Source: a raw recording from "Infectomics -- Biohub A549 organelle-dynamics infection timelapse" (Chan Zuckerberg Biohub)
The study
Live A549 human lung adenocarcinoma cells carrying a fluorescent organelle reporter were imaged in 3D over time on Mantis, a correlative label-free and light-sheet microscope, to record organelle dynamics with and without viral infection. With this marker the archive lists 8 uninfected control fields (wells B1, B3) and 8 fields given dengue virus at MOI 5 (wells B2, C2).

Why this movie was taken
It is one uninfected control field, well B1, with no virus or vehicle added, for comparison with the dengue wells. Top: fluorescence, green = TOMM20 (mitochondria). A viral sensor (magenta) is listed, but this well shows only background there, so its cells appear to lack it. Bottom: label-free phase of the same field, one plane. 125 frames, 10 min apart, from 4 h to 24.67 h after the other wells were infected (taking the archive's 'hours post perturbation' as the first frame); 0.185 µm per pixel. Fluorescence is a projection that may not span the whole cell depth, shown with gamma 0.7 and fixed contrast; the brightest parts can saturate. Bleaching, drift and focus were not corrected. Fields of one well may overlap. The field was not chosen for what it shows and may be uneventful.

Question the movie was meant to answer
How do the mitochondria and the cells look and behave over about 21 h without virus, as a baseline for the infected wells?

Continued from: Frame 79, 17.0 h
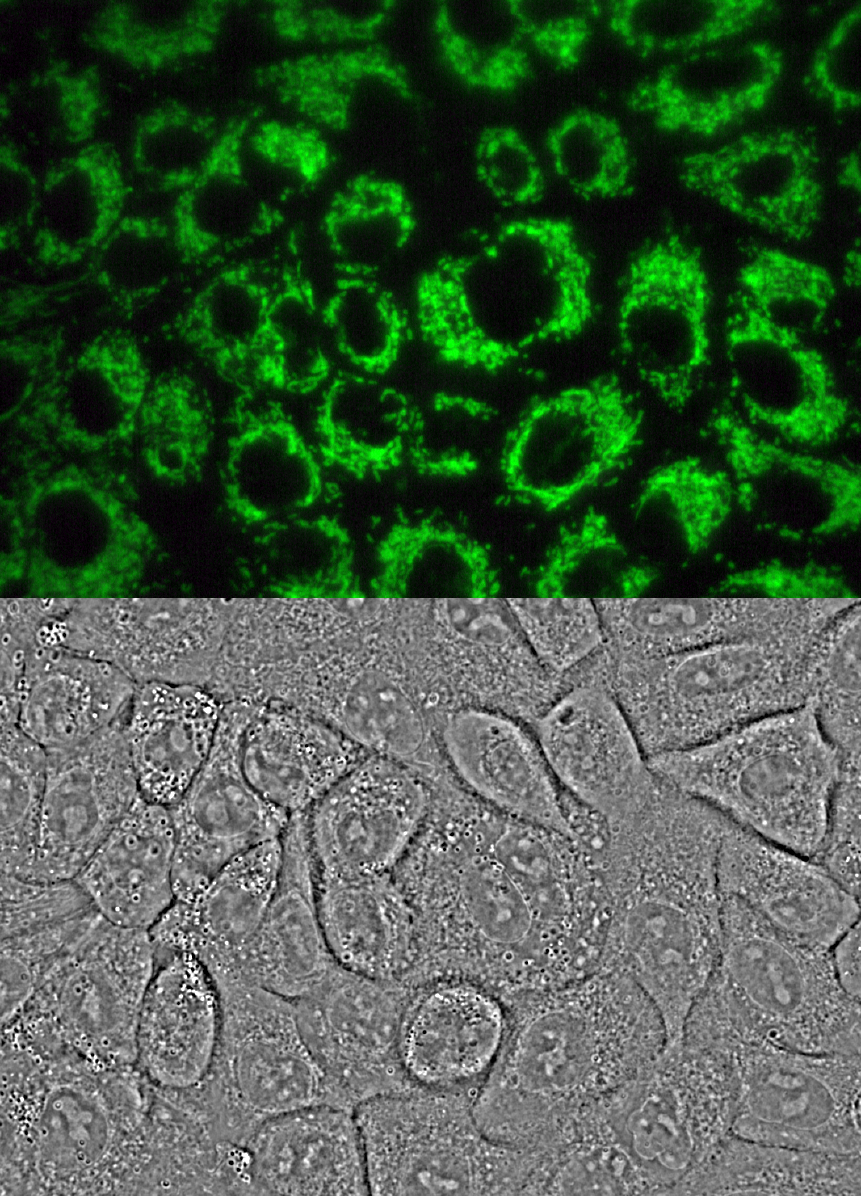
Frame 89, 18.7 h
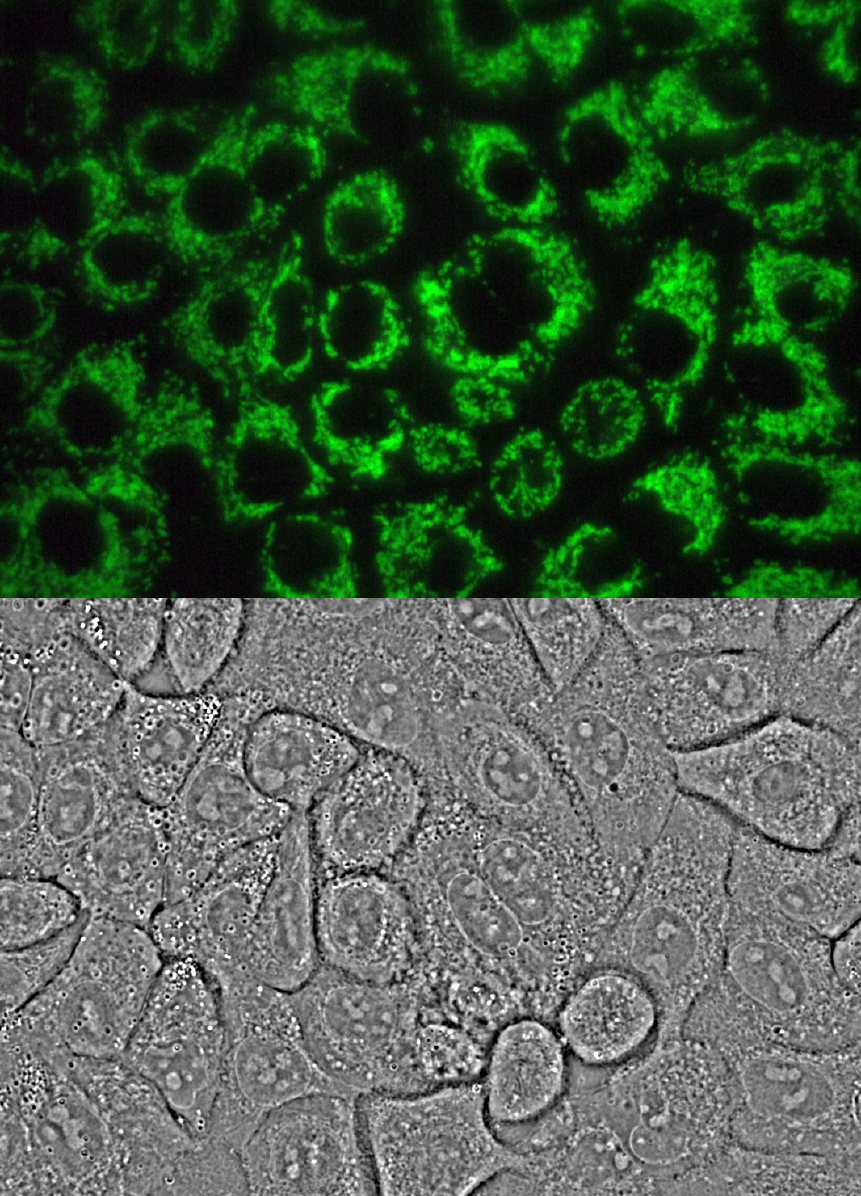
The sheet keeps dividing. The flat cell below and to the right of the binucleate cell still has long tubules around its nucleus at 17.8 h; by 18.2 h they break into short pieces as its margins pull in, and by 18.7 h two rounded daughters carry scattered mitochondria in similar amounts. A cell at the upper left is spherical at 18.0–18.2 h, splits by 18.3 h and is flattening by 18.7 h.

The compact cell, contracted for about 11 hours, changes abruptly. It becomes fully spherical by 18.0 h, its mitochondria close into a ring of short pieces and scatter at 18.5 h, and by 18.7 h two blebbing bodies each hold a cluster. This is probably a late division: its long contraction was not mitosis, and true rounding occupied only the last half hour or so. Apoptotic fragmentation remains possible until they respread.

The two small cells left of the binucleate cell round up again from about 17.5 h, both keeping mitochondria around a clear nuclear area and neither cleaving, so contraction can mimic mitotic shape.

The 16.7 h daughters flatten and regain nucleoli, their mitochondria shifting into one-sided crescents. In the binucleate cell, the ring nearly closes and a few mitochondria line up between the nuclei, supporting one shared cytoplasm.

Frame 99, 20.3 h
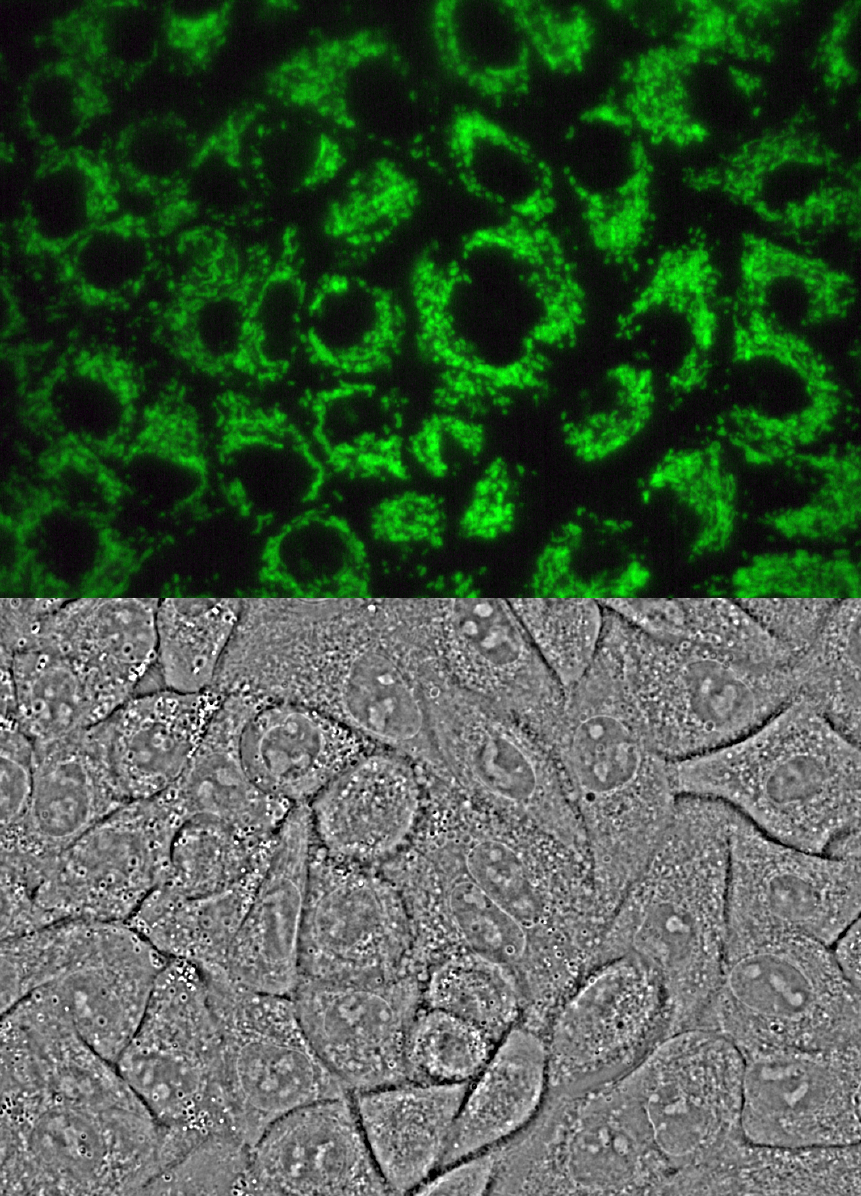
The compact cell's late division now looks likely. Its two blebbing bodies become smooth, separate cells by 19.0 h and stay intact, slowly flattening. Mitochondria in the lower one form a small ring around a nuclear region by 19.5 h and later open toward a crescent, which argues against apoptotic fragmentation.

The other 18.7 h daughters return to interphase shape faster. Their scattered mitochondria are already one-sided at 19.0 h; one daughter tapers into a wedge and the other stays oval with a dense crescent, probably as recovering microtubules regather organelles. The cell at the lower edge also divides: it is spherical with short mitochondria from 18.8 to 19.2 h and two angular daughters are present by 19.5 h.

The binucleate cell's mitochondria close into one ring around both nuclei, further supporting a shared cytoplasm. Its upper-left neighbour, the upper cell of the small pair, has been round since about 17.5 h. From about 19.2 h its mitochondria also cover the nuclear area, and it holds this state for more than an hour without cleaving, so contraction seems likelier than mitosis, though delayed mitosis remains possible.

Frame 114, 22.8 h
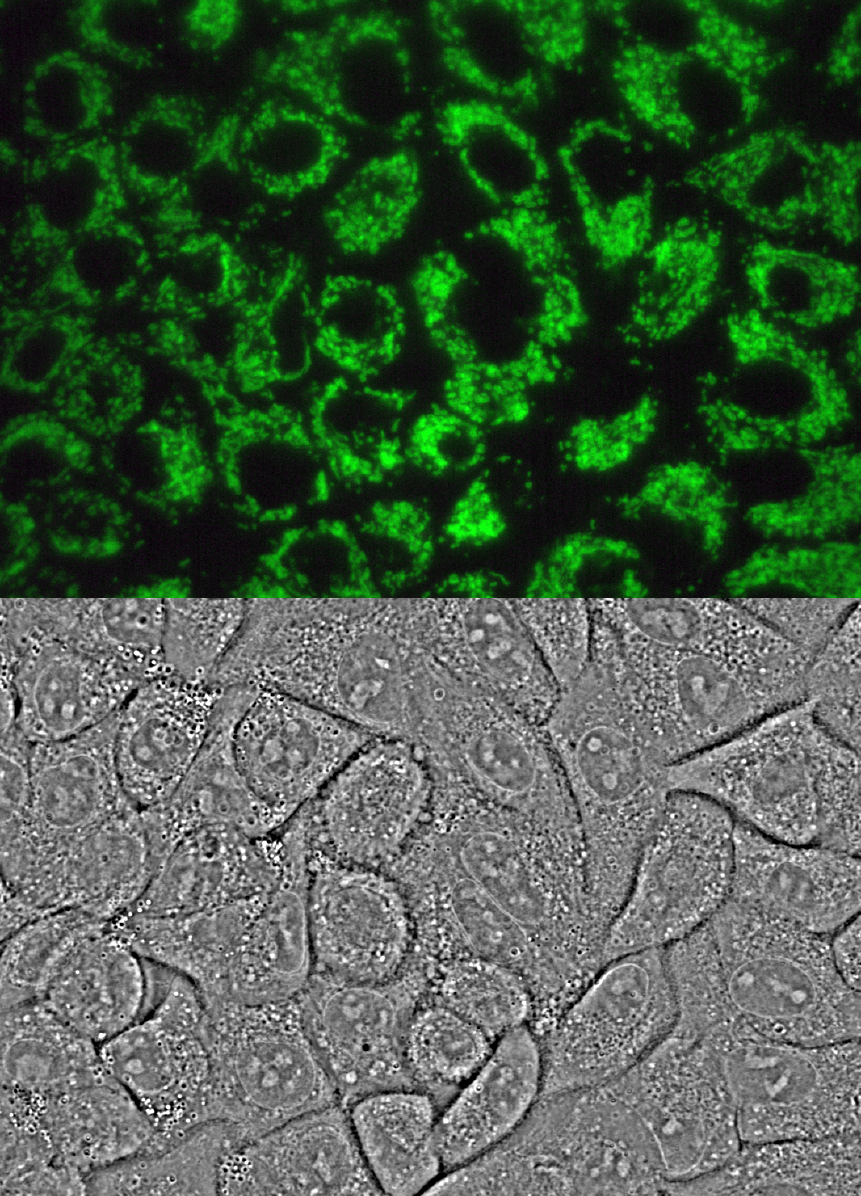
Division appears rarer, and most cells here are reshaping in interphase. The binucleate cell's upper-left neighbour is still uncleaved more than 5 h after it rounded, now a broader oval with a softer border and mitochondria over its nuclear area, which makes delayed mitosis less likely than sustained contraction.

The compact cell's two daughters remain intact and flatten as nuclei become visible, further supporting late division over apoptosis. The binucleate cell's ring reopens at its upper left from about 21 h, so that closure was temporary, although both nuclei remain together. The granular cell to its upper left does the opposite, spreading its mitochondria from a one-sided arc into a complete ring by about 21.2 h, probably along microtubules.

To the right of the binucleate cell, another cell draws in its margins while its mitochondrial cap closes around and then over the nucleus; contraction or mitotic entry could explain this. In the lower-left corner a large cell rounds at 22.0–22.2 h and short mitochondria fill its nuclear area; by 22.7 h a smaller body and separate mitochondrial rings have replaced it, so it probably divided. A sphere at the left edge at 22.0 h also gives way to flatter cells, suggesting another division, though cleavage is not resolved.

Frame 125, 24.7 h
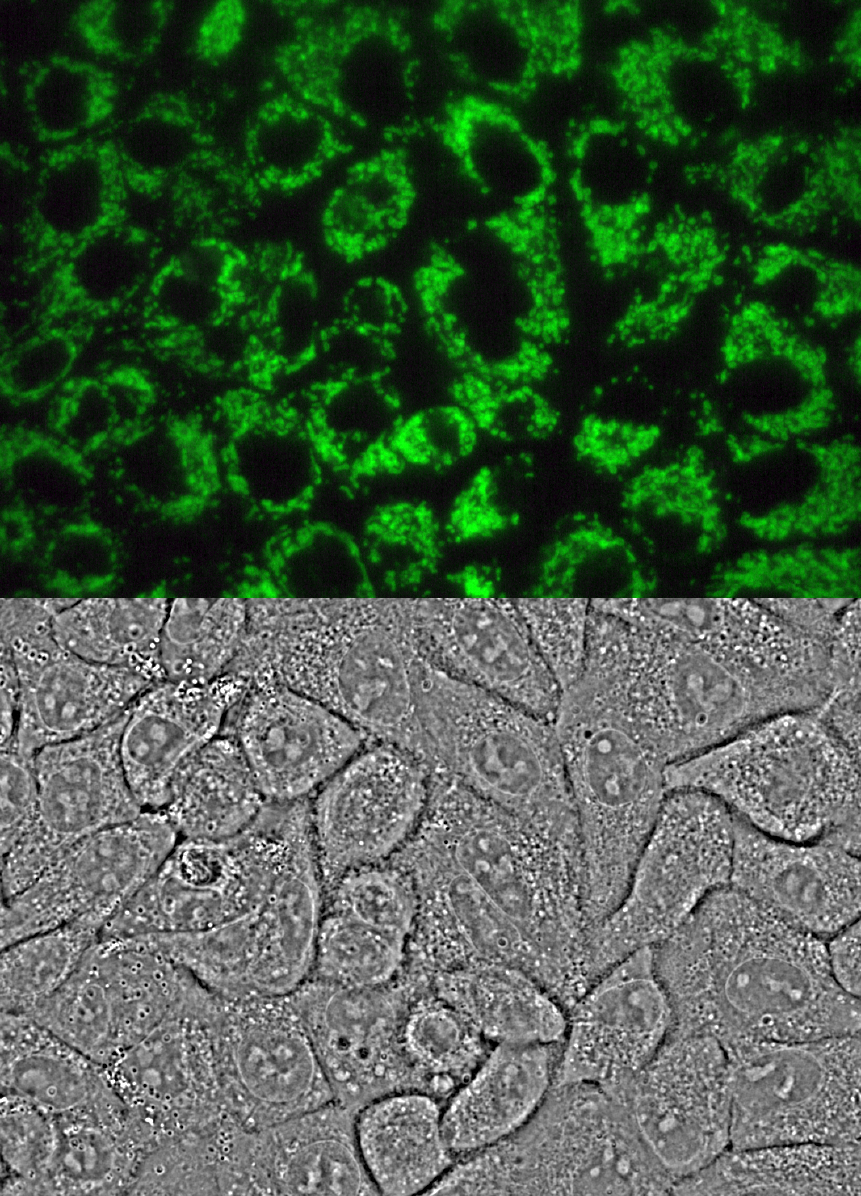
The uninfected sheet is still dividing as recording ends. The granular cell immediately left of the binucleate cell rounds by 23.2 h, and its perinuclear ring breaks into short pieces scattered across the cell by 23.5 h. Two daughters with separate mitochondrial rings are present by 24.0 h, and nuclei are visible in both by 24.7 h. A rounded cell at the left probably also divides around 23.2 h, leaving two adjacent rings.

The binucleate cell's upper-left neighbour never cleaves. Its mitochondria partly clear from the nuclear area, supporting sustained contraction. The contracted cell to the right also loosens its network without dividing, weakening the case for mitotic entry. The binucleate cell keeps both nuclei inside one broad, open ring.

In a left-side cell, a refractile inclusion grows more distinct, possibly a vacuole or engulfed debris. As a baseline, this field shows mitochondria reversibly switching between perinuclear rings, caps and mitotic fragments, without widespread collapse or cell loss. On top of that switching, interphase mitochondria have become shorter than at the start, with an average traced length of about 2.4 µm against 2.9 µm in the first hours, including in the triangular cell near the right edge, which never divides.

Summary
These uninfected A549 cells form an adherent sheet that keeps dividing and closes its gaps over 21 h. Their mitochondria, outlined by TOMM20, sit around the nucleus as rings, caps or crescents, and cells switch between these layouts within tens of minutes to hours, probably by microtubule transport and changes in cell shape.

I followed about 17 divisions and a few probable ones, from 4.5–5.0 h to 23.2–24.0 h, with none resolved from about 12.5 to 15 h and few at 20–22 h. The usual sequence is margin withdrawal, rounding over retraction fibres, mitochondria broken into scattered short pieces, cleavage, then respreading. Rounding to cleavage often takes about half an hour. Perinuclear rings or caps usually return within an hour of cleavage, fitting mitotic fission and dispersal followed by reorganisation.

Other cells contract without dividing, some briefly and one for about 7 h, from 17.5 h to the end. One central cell, probably binucleate, stays intact throughout. Beneath these cycles, interphase mitochondria shorten gradually: average traced length falls from about 2.9 µm in the first hours to 2.4 µm in the last.

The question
The movie answers this largely. Without virus, the cells stay attached, spread and proliferate, and none clearly dies. The 4.0 h frame shows tubular networks and bare gaps; 7.0 and 10.5 h show retraction, division and respreading; 17.0 and 24.7 h show a continuous, denser sheet with perinuclear but more fragmented mitochondria. Rounding, perinuclear clustering or short mitochondria alone would therefore not indicate dengue, although dengue protease is known to cut mitofusins and impair fusion in A549 cells [PMC4696832]. The same length measure falls about as much, or slightly less, in three other control fields and two dengue fields, so it does not separate them here. Infected cells need time-matched controls. Cells near the field's edges may leave view, focus and limited projection depth affect apparent length, and TOMM20 does not report function.

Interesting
Interphase mitochondria shorten with time. A triangular cell near the right edge that never divides shows it too, so it is not just an accumulation of mitotic or newborn cells. Control fields that still have wide bare gaps also shorten, which makes crowding unlikely to be the only cause. Nutrient depletion, light stress or altered fusion–fission balance could explain it. I am confident of the trend, not the cause. Test: segment length in full stacks, comparing unilluminated fields, fresh medium and Drp1 inhibition.

A probably binucleate cell persists without dividing. Its paired nuclei stay together while one mitochondrial population rearranges around both. Earlier failed cytokinesis or cell fusion could explain it, and it may be arrested, although 21 h is too short to prove arrest. I am fairly sure of one cytoplasm. Test: membrane and DNA labels, p21 staining and longer tracking.

Roundness and mitosis separate here. The compact cell stays contracted for about 11 h before probably dividing at 18.7 h, while one of two small neighbours stays round for hours without cleaving and the other divides only at the end. Delayed G2 or weak adhesion could explain them. Confidence in the compact cell's division is moderate to high, in the cause low. Test: a FUCCI cell-cycle reporter, a chromatin label and adhesion markers.

